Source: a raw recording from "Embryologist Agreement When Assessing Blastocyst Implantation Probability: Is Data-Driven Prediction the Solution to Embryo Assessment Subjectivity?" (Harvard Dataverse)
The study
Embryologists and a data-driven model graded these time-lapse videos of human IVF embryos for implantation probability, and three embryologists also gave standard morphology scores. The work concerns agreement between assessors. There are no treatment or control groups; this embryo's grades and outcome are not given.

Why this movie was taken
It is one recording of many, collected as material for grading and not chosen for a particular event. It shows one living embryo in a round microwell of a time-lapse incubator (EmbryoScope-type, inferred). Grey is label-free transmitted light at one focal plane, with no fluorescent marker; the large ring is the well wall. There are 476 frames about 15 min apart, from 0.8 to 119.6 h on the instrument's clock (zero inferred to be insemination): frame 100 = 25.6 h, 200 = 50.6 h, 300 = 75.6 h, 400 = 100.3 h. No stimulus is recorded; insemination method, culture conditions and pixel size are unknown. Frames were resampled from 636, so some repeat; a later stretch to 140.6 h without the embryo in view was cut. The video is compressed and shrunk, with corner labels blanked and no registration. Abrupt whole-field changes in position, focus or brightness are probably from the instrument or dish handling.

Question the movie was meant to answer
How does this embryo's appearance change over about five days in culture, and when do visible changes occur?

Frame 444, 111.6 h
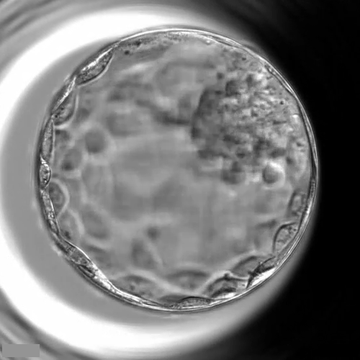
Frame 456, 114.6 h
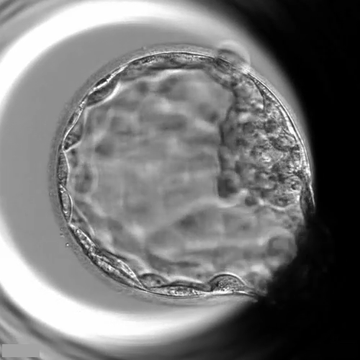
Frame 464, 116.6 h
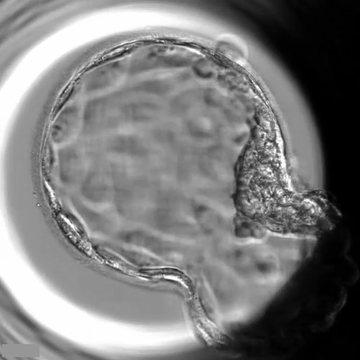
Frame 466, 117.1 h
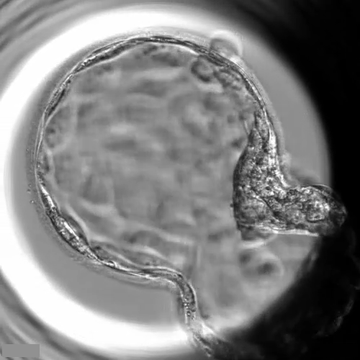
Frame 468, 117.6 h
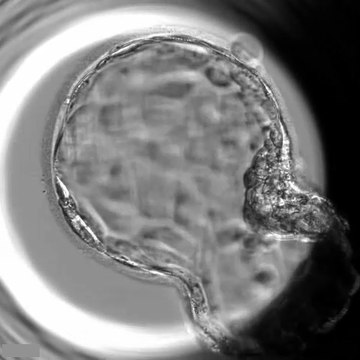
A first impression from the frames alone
Refilling after the deep collapse is several times faster than the first filling. Measured roughly on the sheets: relative to the 111.6 h diameter, the embryo is about two-thirds as wide at 112.6 h and about nine-tenths at 114.6 h. If near-spherical, nearly half of the full volume returns in about 2 h. The undisturbed expansion from 98.8 to 105.8 h added a similar share in about 7 h, so refilling is around three times faster, from a smaller epithelium. Inference: with the zona open and the sheet slack, back-pressure is low, so pumping may have been limited by pressure or leakage rather than pump capacity. More pump protein by then, or unfolding of a slack sheet, could also contribute.

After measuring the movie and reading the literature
Collapsed human blastocyst refills faster than it first filled
After suddenly losing about four-fifths of its outlined volume, this human embryo swelled back to just over half of it in two hours, about two to five times faster than its first filling depending on the comparison, and the one other deep collapse seen refilled quickly too.

What cannot be tested comes first: no pressure, leak or pump activity was measured, depth is unseen, and neither deep collapse occurred inside a zona (the embryo's shell) proven intact. The cause of the fast refill therefore stays open.

The fast refill itself is real. Between 111.6 and 111.8 h the embryo collapsed to a fifth of its outlined volume. Outlines checked on overlays then show radius rising from 81 to 115 px in 2.0 h, from 19% to 55% of full volume. The same volumes took 9.5 h the first time, a ratio of 4.7; against the briskest uninterrupted first filling it is 2.2-2.9. Outline bias and frame resampling cannot make it; a flattened shape could exaggerate it. The reader's end frame is unsafe, since the embryo bulges out of view from frame 455.

Faster refill appeared in 2 of 2 deep collapses. LNCG_640 went from 30% to 86% in 2.75 h against 14.5 h first time. Shallow collapses are mixed. In the main movie the 108.8 h recovery was fast (13.3% of full volume per h) but the 96.6 h one was on trend (5.5). DYYX_1031, with no visible zona opening, recovered its first collapse 1.7 times faster, or 1.2 counting an initial lag, and later ones about 3 times faster in radius, with limited overlay checks. EIBU_1092 showed no collapse in the frames sampled.

The reader proposed low back-pressure because the zona was open and the sheet slack. For relief of load: 3.1% per h at the plateau, 13.3 after the shallow collapse, up to 22.8 after the deep one, and slowing as the main embryo met its zona. Against: the refill starts slowly when load should be least; the shallow recovery holds its rate up to full size; LNCG does not slow on zona contact and spurted at 15% per h before collapsing; and the deep refill is only 1.35 times the shallow recovery just before it. An open zona is not required for some speed-up, but hints of breach in both deep cases mean depth and breach cannot be separated. I favour greater late capacity plus relief of load, at about even odds.

The record does not mention it; the paper was not available. The nearest paper opened reports that most human blastocysts re-expand within 3 h, with leak, tension relief and resealing. Faster refilling of a drained lumen is known in the zebrafish ear. What is left is a matched-volume comparison in two human embryos.

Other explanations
1. Rising capacity with age (more cells, pumps, tighter junctions): about 25% as sole cause. For: first-filling rate rises from 2.4 to 7%/h; age-matched excess of deep over shallow recovery is only 1.35; constant 13%/h at 109-111 h. Against: the plateau at 3.1%/h an hour or so earlier.
2. Zona already stretched, thinned or opened, so less work the second time: about 15%. For: zonae stay large after collapse; thin bulge near the later exit site in main (frames 445-447); break and outside vesicle in LNCG from about frame 462 with a filling spurt then. Against: speed-up in DYYX without visible breach, though that zona had been stretched too.
3. Unfolding without pumping: about 5%. Fluid must still enter; outline already smooth by frame 446.
4. Artefact: about 5%. One focal plane gives a projected outline; flattening would inflate volumes. Round outline, bias tests and a second embryo speak against it; depth is unseen. Resampling cannot explain it: no repeated frames in the refill.

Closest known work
Nearest: PMC11247853 (passages read): human time-lapse, collapses timed by AI; most embryos re-expanded within 3 h; leak relaxes tension, gaps close, embryo expands again. Same event and time scale. Left as new: only the matched-volume comparison with first filling, in two embryos.
PMC6773445 (passages read): punctured zebrafish ear vesicle; fluid flux rises after puncture and decays to the unpunctured level; pressure negatively regulates flux. Same principle; different organ, pressure measured, control side.
PMC6334947 (passages read): thawed human blastocysts; expansion rate to 4 h correlates with trophectoderm cell number (r 0.558).
PMC6993169 (passages read): collapse over 50% and outcome; cites mouse puncture re-expansion (Glass 1973) and Niimura 2003, which were not opened and may contain the comparison.
Not opened (openings only): PMC11595650, PMC10546075, PMC9736480, PMC10573500.

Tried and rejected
First outline tracker was biased 3-5 px outward. The second slipped inward after frame 450; refill then used hand-seeded ellipses with re-fit and overlays. Automatic tracking failed on oval LNCG; hand-read extents were used, overlaid only for the refill, not for its first filling. DYYX fits were overlaid for eight frames and are poor at frame 418. Cavity was not separated from cell volume. Zona opening before collapse could not be settled. A proportionality between rate and collapse depth was considered and dropped: too few events, and the 96.6 h dip does not fit.

